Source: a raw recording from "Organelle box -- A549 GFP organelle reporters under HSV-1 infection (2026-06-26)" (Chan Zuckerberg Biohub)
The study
Live A549 human lung adenocarcinoma cells, each well carrying one GFP-tagged organelle marker (NPM1, H2BC21, SLC3A2, ACTB, G3BP1 or CLTA), are left uninfected or given mCherry-tagged herpes simplex virus 1 at MOI 3 and imaged on a spinning-disk confocal.

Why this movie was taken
It is one field of many in a collection pairing organelle reporters with infection; it was not chosen for what it shows and may be uneventful. For this marker there are 32 infected fields (wells B6, C6) and 9 uninfected fields (A6). Top left: GFP-CLTA, marking clathrin-coated vesicles (maximum projection, which may not span the whole cell depth). Top right: label-free phase, one plane. Bottom left: viral mCherry, a reporter of infected cells, one plane. Bottom right: Hoechst (DNA), one plane. 0.352 µm per pixel. Seven frames, at 0, 3, 6, 9, 12, 15 and 18 h after virus was added; cells can move, divide or detach unseen between them. Fluorescence is shown at gamma 0.7 with fixed contrast, and the brightest parts can saturate. Bleaching, drift and focus are uncorrected. Fields of one well may overlap and are not independent replicates.

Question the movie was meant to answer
Do the clathrin marker, cell shape, viral mCherry and DNA stain change over 18 h after virus addition, and if so when and in which cells?

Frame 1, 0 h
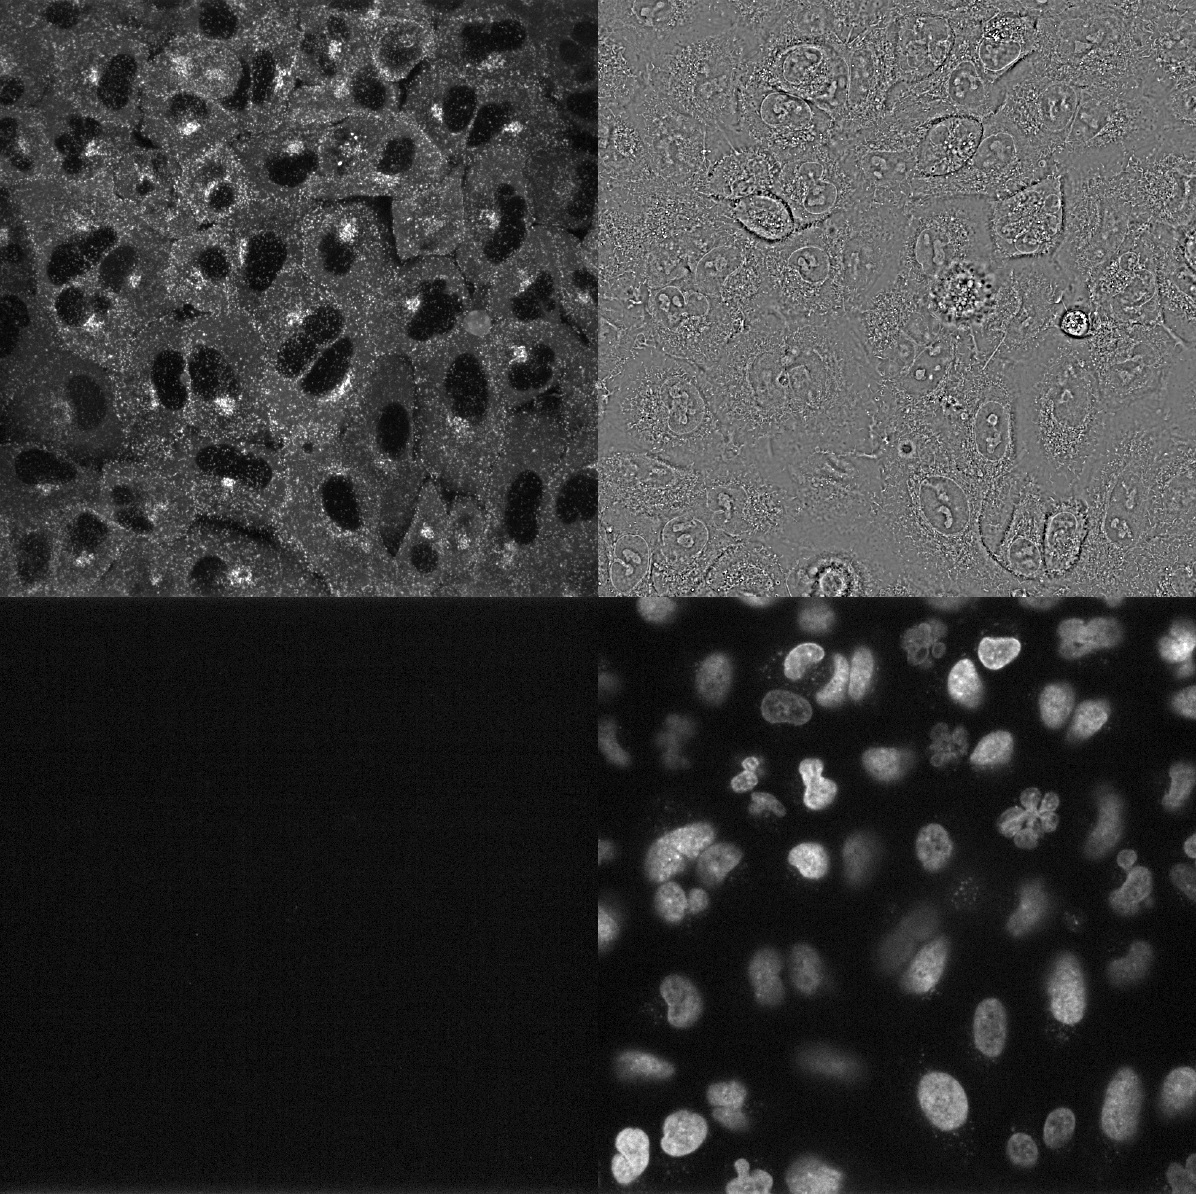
These A549 cells form a nearly confluent epithelial sheet whose membrane traffic is reported by GFP-CLTA, clathrin light chain A. Light chains bind heavy chains in three-legged triskelia, which assemble into coats that bud vesicles from the plasma membrane during endocytosis and from the trans-Golgi network and endosomes during sorting. Both pools are evident: fine puncta scattered through each cell, probably coated pits and vesicles, and a bright juxtanuclear cluster where the trans-Golgi and recycling endosomes normally sit. The haze between puncta is probably unassembled clathrin in the cytosol, and nuclei exclude the marker.

The experiment asks what HSV-1 does to this system. In other work, the virus delivers its genome to the nucleus, expresses genes in a cascade, replicates DNA in nuclear compartments, and wraps new capsids in trans-Golgi or endosome-derived membranes, so clathrin's home compartments lie on its exit route.

At 0 h, no cell has detectable viral mCherry, as expected before viral gene expression. Most cells are flat and spread with clear nucleoli; a few are rounded or refractile. Several nuclei are already lobed or flower-shaped, and marker level varies between cells. These irregularities predate any plausible viral effect, so later nuclear distortion must be judged against them.

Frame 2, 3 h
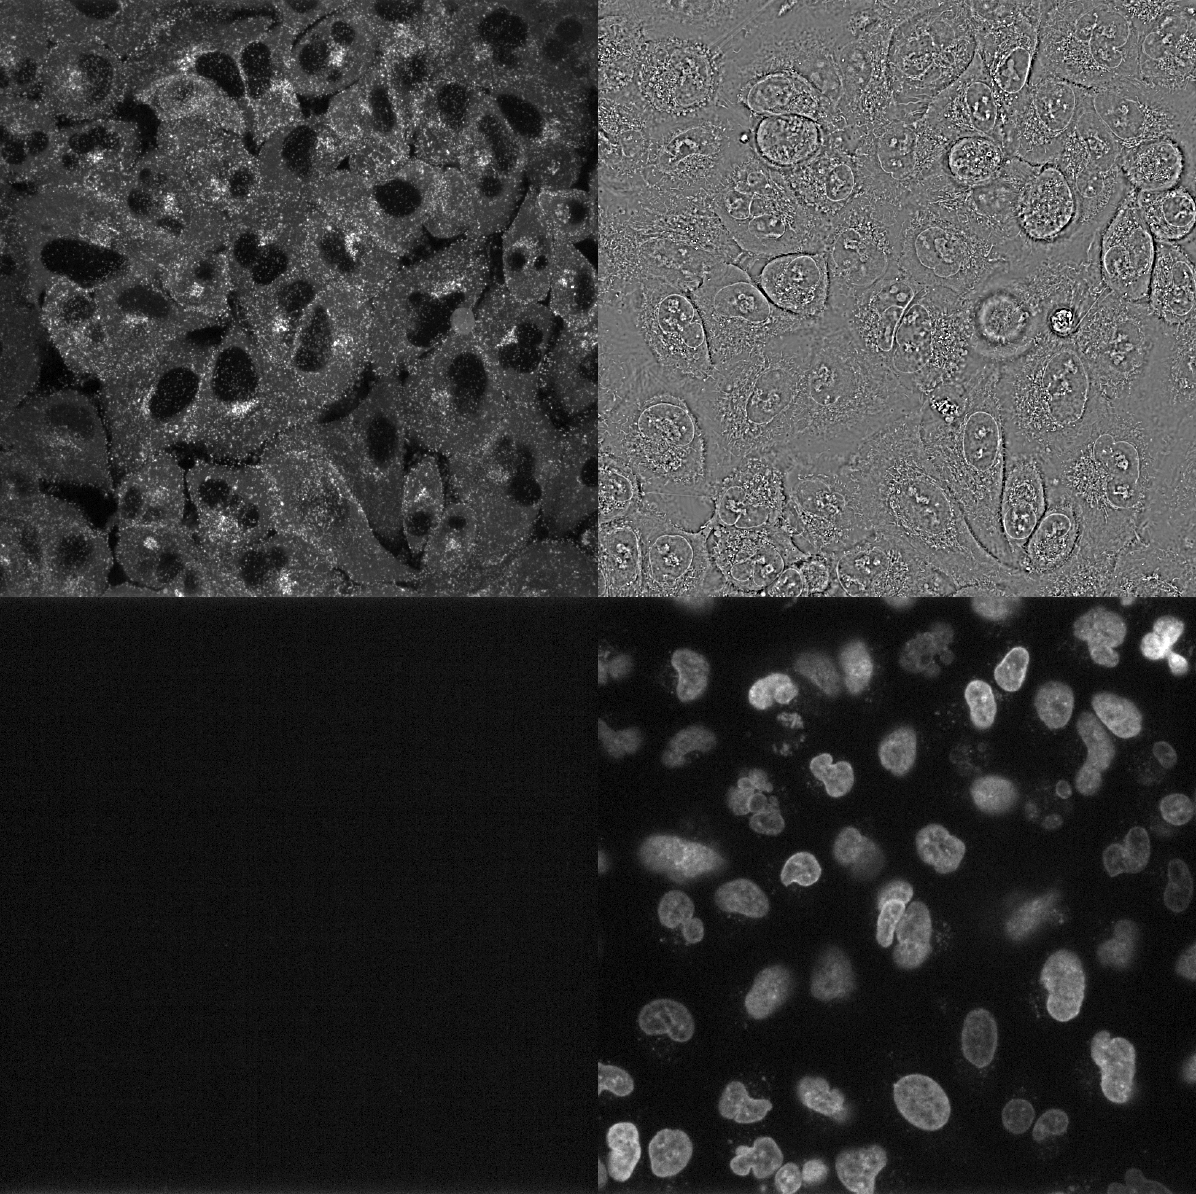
The cells are still before detectable reporter expression: no cell shows viral mCherry at 3 h. In other work, HSV-1 entry and immediate-early transcription are usually under way by now, and a fluorescent reporter may lag behind them, so its absence does not show that cells are uninfected.

The sheet has rearranged. Cells and nuclei have shifted, more gaps separate neighbours, and more cells have sharp, raised borders. This suggests partial retraction or weaker spreading, but ordinary motility or a response to handling could do the same. Two rounded, granular cells now sit near the positions of two cells that had flower-shaped nuclei at 0 h. If they are the same cells, their faint, separated DNA bodies could be nuclear lobes cut by the focal plane or true fragments; the preexisting shape makes a viral cause doubtful.

Clathrin still forms scattered puncta and juxtanuclear clusters. Some clusters look looser, but most cells retain both pools, so coat assembly and trans-Golgi/endosomal organization appear broadly preserved.

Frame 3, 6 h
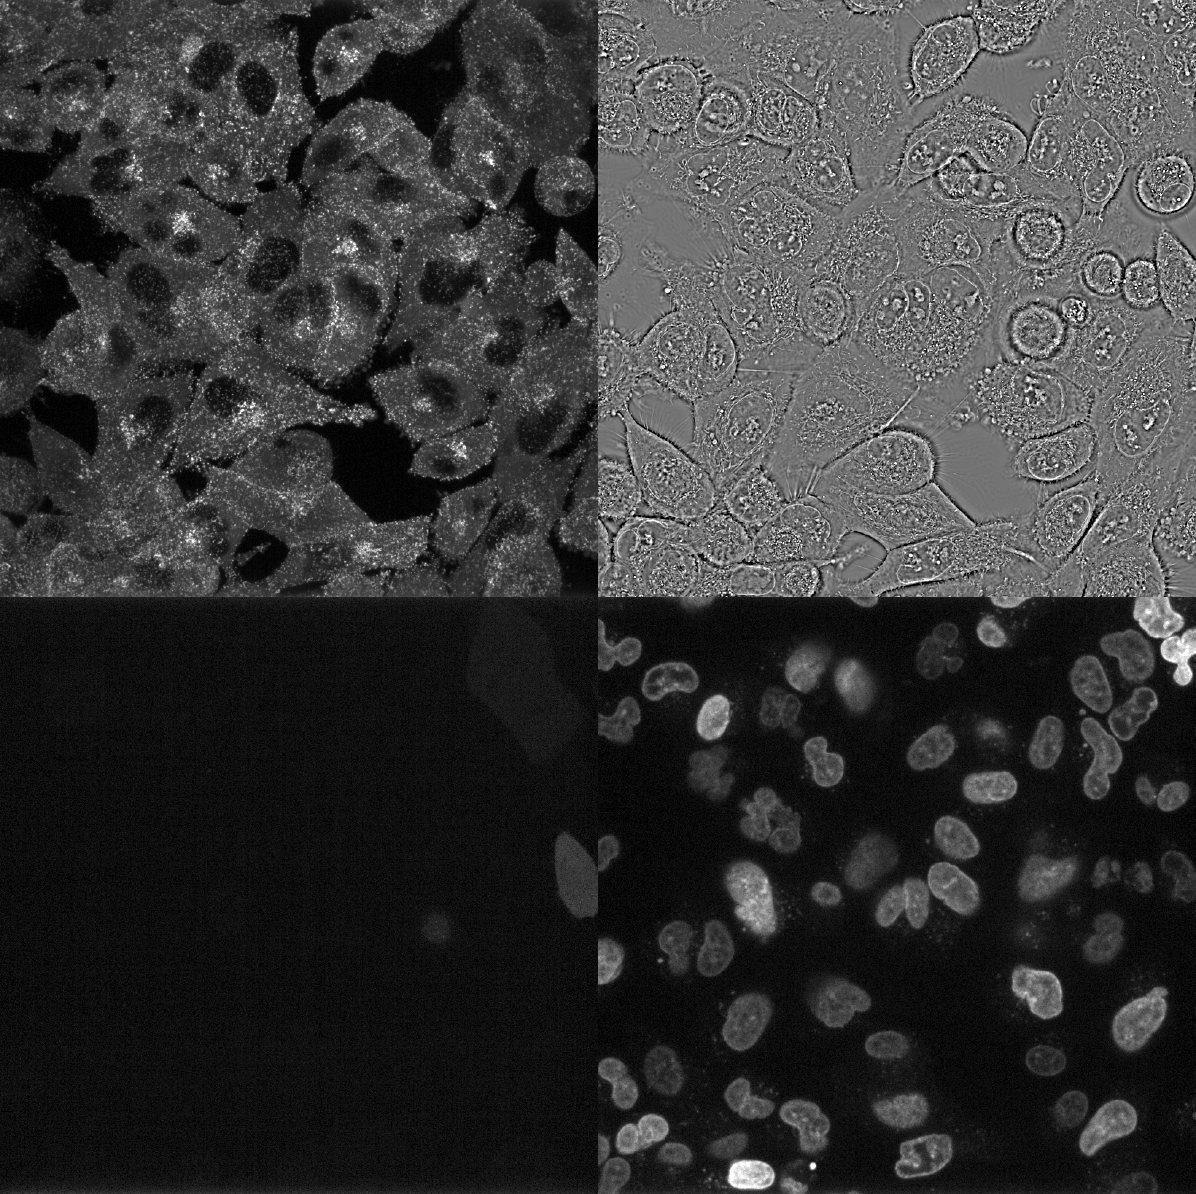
The first cells have entered detectable viral gene expression: mCherry is moderate in one angular cell and faint in two others, one broad and flat, one small and rounded. The reporter fills the cell bodies diffusely, as expected of soluble protein or of a tagged viral protein still in the cytoplasm. Such staggered onset in other HSV-1 infections reflects differences in genome delivery and expression timing, so negative neighbours may still be infected.

The sheet has retracted further, its cover falling from about 95% to 88% of the field. Cells draw their margins inward, leaving gaps crossed by thin processes, probably retraction fibres still anchored to the substrate, and several have rounded. Most retracting cells lack mCherry, yet uninfected fields spread and close gaps over the same hours. That favours infection below detection or signals from infected cells over general culture stress.

Nuclear change has also begun. About one in seven nuclei now has an interior dimmer than its rim, some in the broad positive cell and others in cells without reporter. Uninfected nuclei almost never look so at 6 h, so early chromatin displacement is likelier than focus alone. Clathrin keeps its puncta and juxtanuclear clusters in most cells; the broad positive cell is dimmer and hazier, which baseline variation could explain.

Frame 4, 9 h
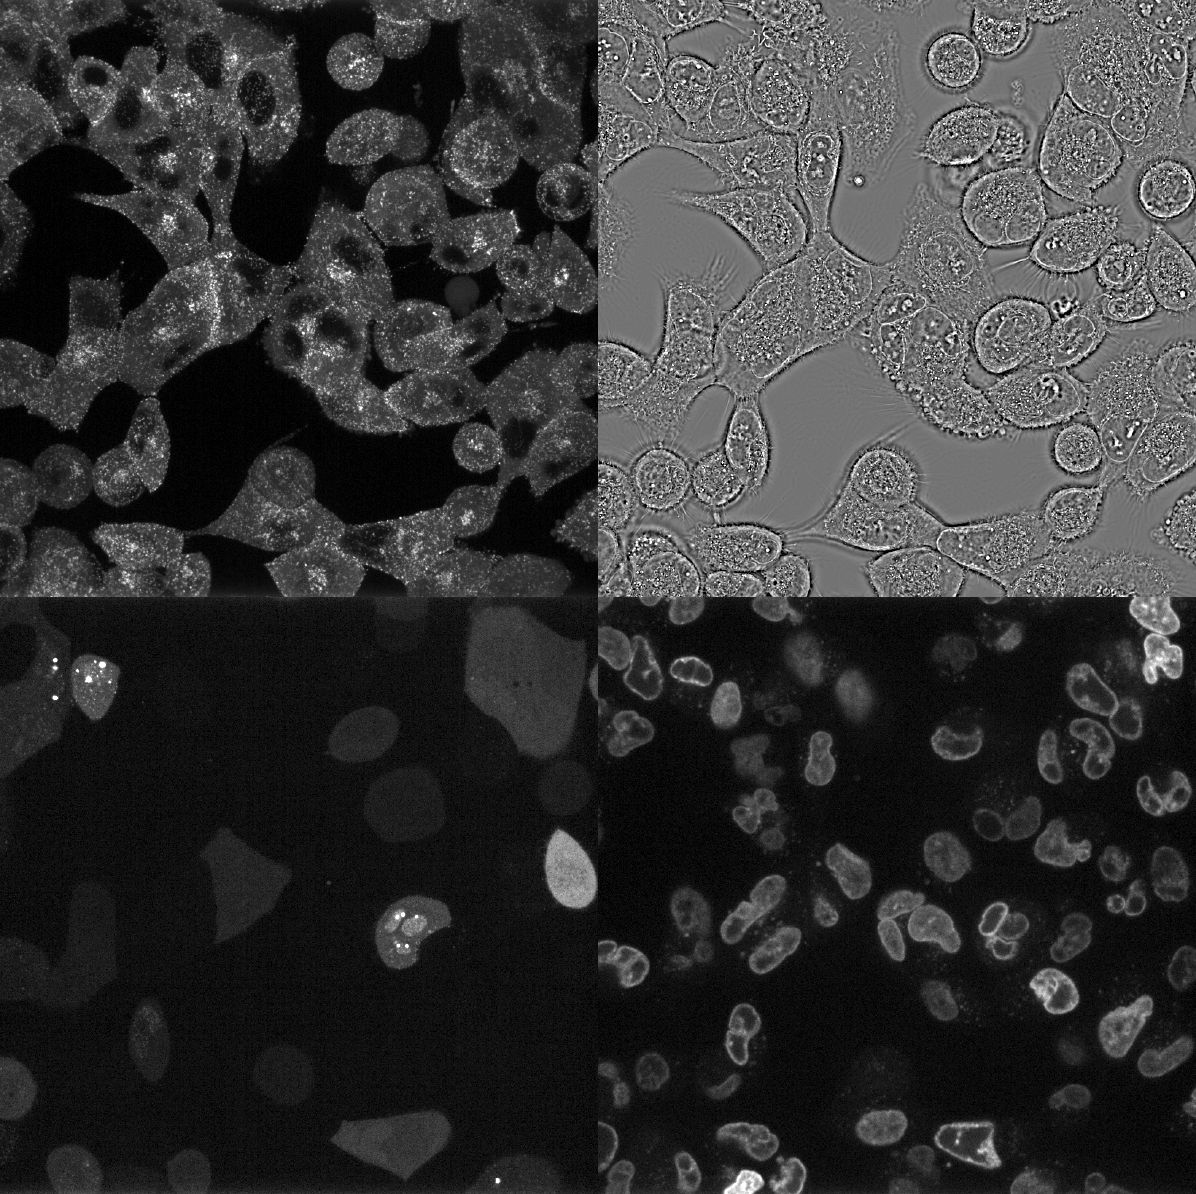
Infection has become widespread: well over a dozen cells now express viral mCherry at uneven levels, and the angular and broad cells positive at 6 h have brightened three- to fourfold. In at least two cells the reporter also forms intense bodies overlying the nucleus, and in one it fills spaces within DNA-rimmed lobes. These are probably nuclear sites of viral replication or assembly, suggesting that mCherry may be fused to a viral protein. Aggregates are an alternative: tagging the capsid protein VP26 can make it clump in nuclei, often without capsids (PMC3432071).

About a quarter of nuclei, including some in positive cells, now have pale interiors and bright DNA rims. In other HSV-1 infections, growing replication compartments push host chromatin outward (PMC6832731), and uninfected nuclei stay filled here.

The sheet has broken into islands joined by narrow bridges, cover has fallen to about 69%, and more cells are rounded. Many are now positive and uninfected fields keep spreading, so virus-driven loss of adhesion is the likeliest reading, though adhesion itself is not reported. Clathrin still forms puncta; several rounded positive cells lack a compact juxtanuclear cluster, which could reflect Golgi/endosome dispersal or rounding alone.

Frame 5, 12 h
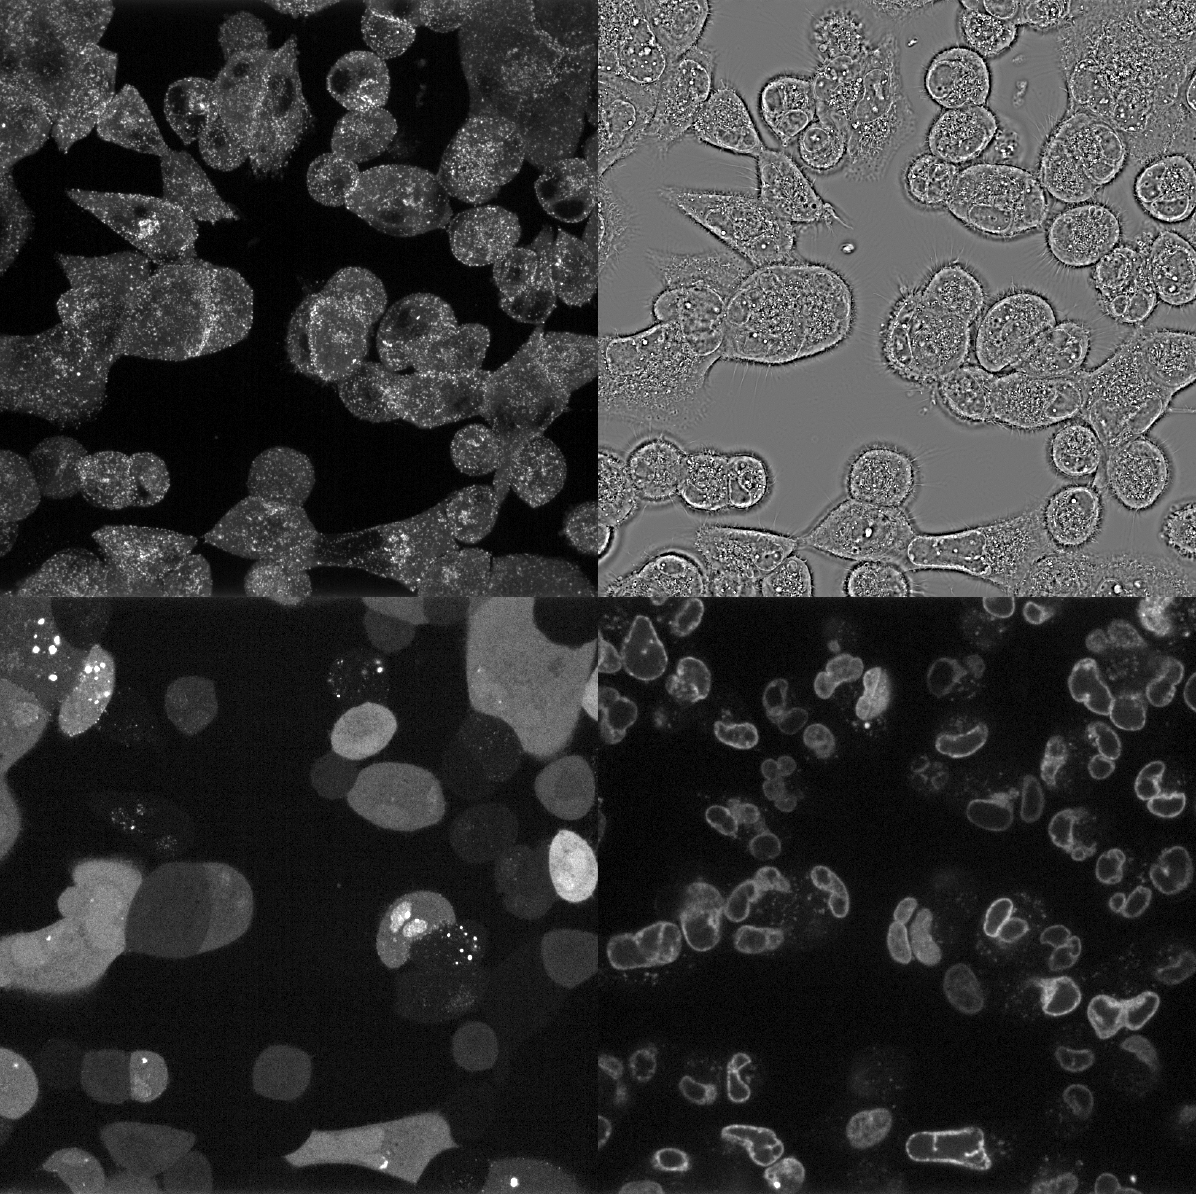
Viral gene expression has spread to about two-thirds of cells by 12 h, and earlier positives are brighter. In the bean-shaped cell, mCherry inside the DNA-rimmed lobes has grown to fill much of two of them, supporting nuclear replication or assembly sites. A spindle cell with no clear signal at 9 h now has foci inside its nuclear lobes but almost no diffuse signal, whereas the broad cell positive since 6 h remains mostly diffuse. The two patterns are therefore not simply successive stages; differing infection states or a mixed reporter population could explain them.

About half the nuclei now have pale interiors and thin DNA rims, consistent with chromatin displacement by replication compartments. Bridges between islands have broken and many cells are rounded, fringed by probable retraction fibres. Sharp mCherry steps between most touching cells argue against fusion there. One body has brightened about eightfold, however, and its even signal spans two nuclei where two weakly positive cells touched at 9 h; they may have fused, or one may be binucleate.

Clathrin still assembles into puncta at unchanged density, but compact juxtanuclear clusters have fallen to about one per two nuclei, from roughly one each at 0 h. One bright, spread infected cell keeps its cluster, so infection alone does not promptly disperse it; rounding may contribute.

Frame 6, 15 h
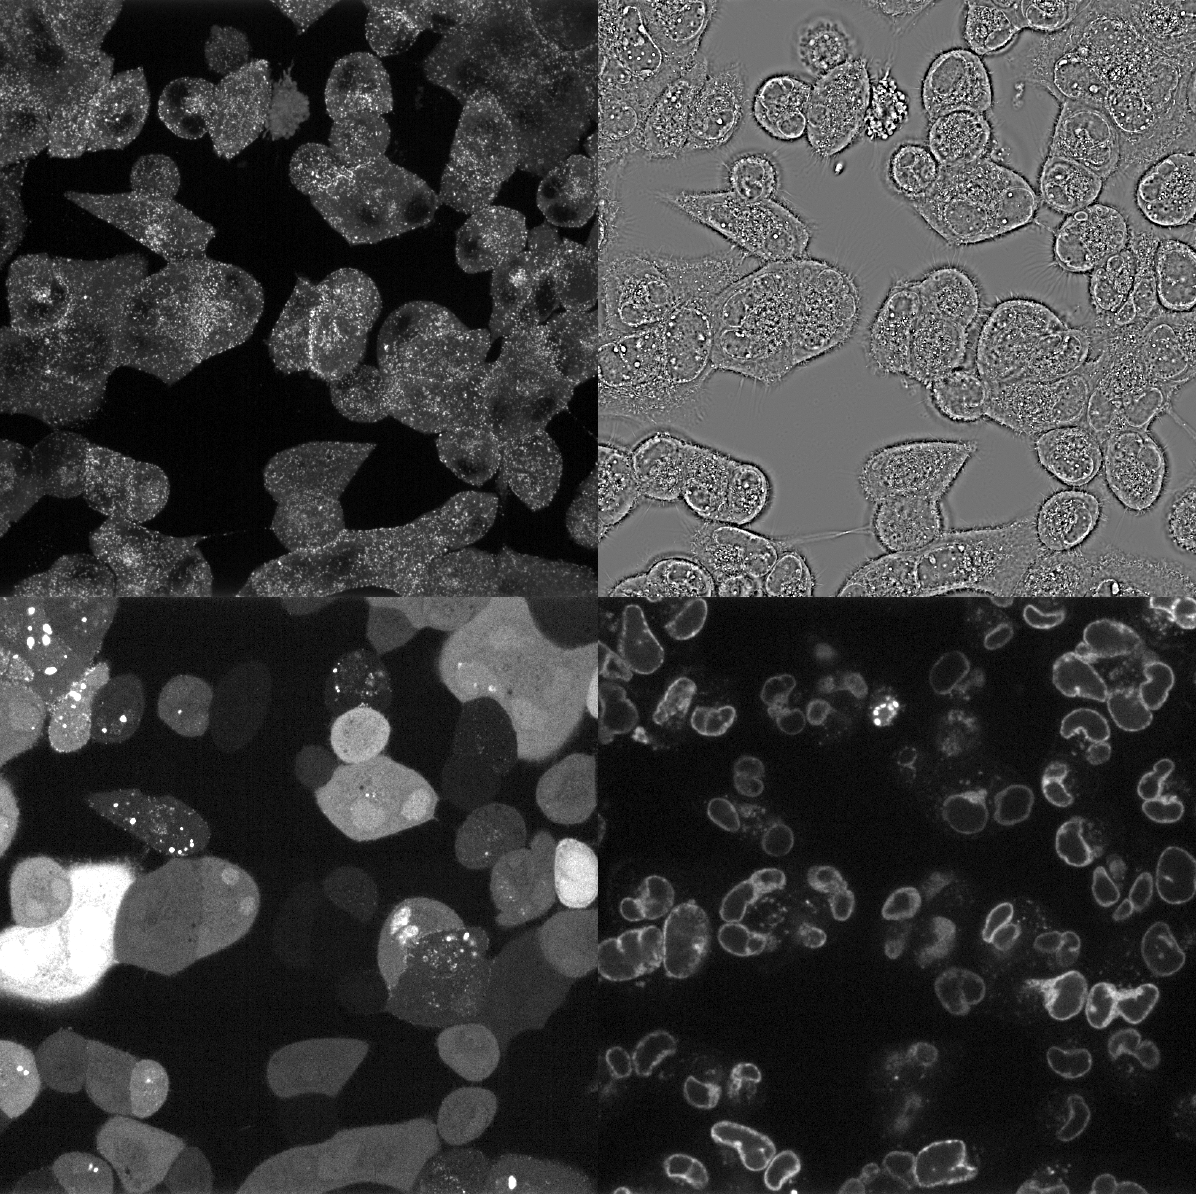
Infection is deepening within cells that were already positive. The body that joined two nuclei under one even signal at 12 h now saturates its mCherry, although it came from weakly positive cells at 9 h; the broad cell positive since 6 h has brightened less. Neighbours touching the saturated body stay far dimmer, so its contents are not spreading into them. In several diffuse cells mCherry is now enriched within the DNA-rimmed nuclei, so the diffuse pattern can also gain a nuclear pool.

The spindle cell has gained diffuse signal. Its largest bodies remain inside the nuclear lobes, mostly near the DNA rim, while small, dimmer spots have appeared between the lobes and along the cell margin. The spots between the lobes sit where its clathrin cluster lies, as expected if viral protein or particles reach trans-Golgi or endosomal membranes for wrapping, though one plane cannot show export.

That clathrin cluster has loosened without rounding, and the bright, spread cell that kept its cluster at 12 h has now lost it, so rounding alone cannot explain dispersal; puncta persist, so coats probably still assemble. Retraction is not one-way, because some rounded cells are angular again.

One mCherry-negative cell has shrunk into a granular body with condensed, fragmented DNA and hazy clathrin, resembling apoptosis; undetected infection or stress could be responsible.

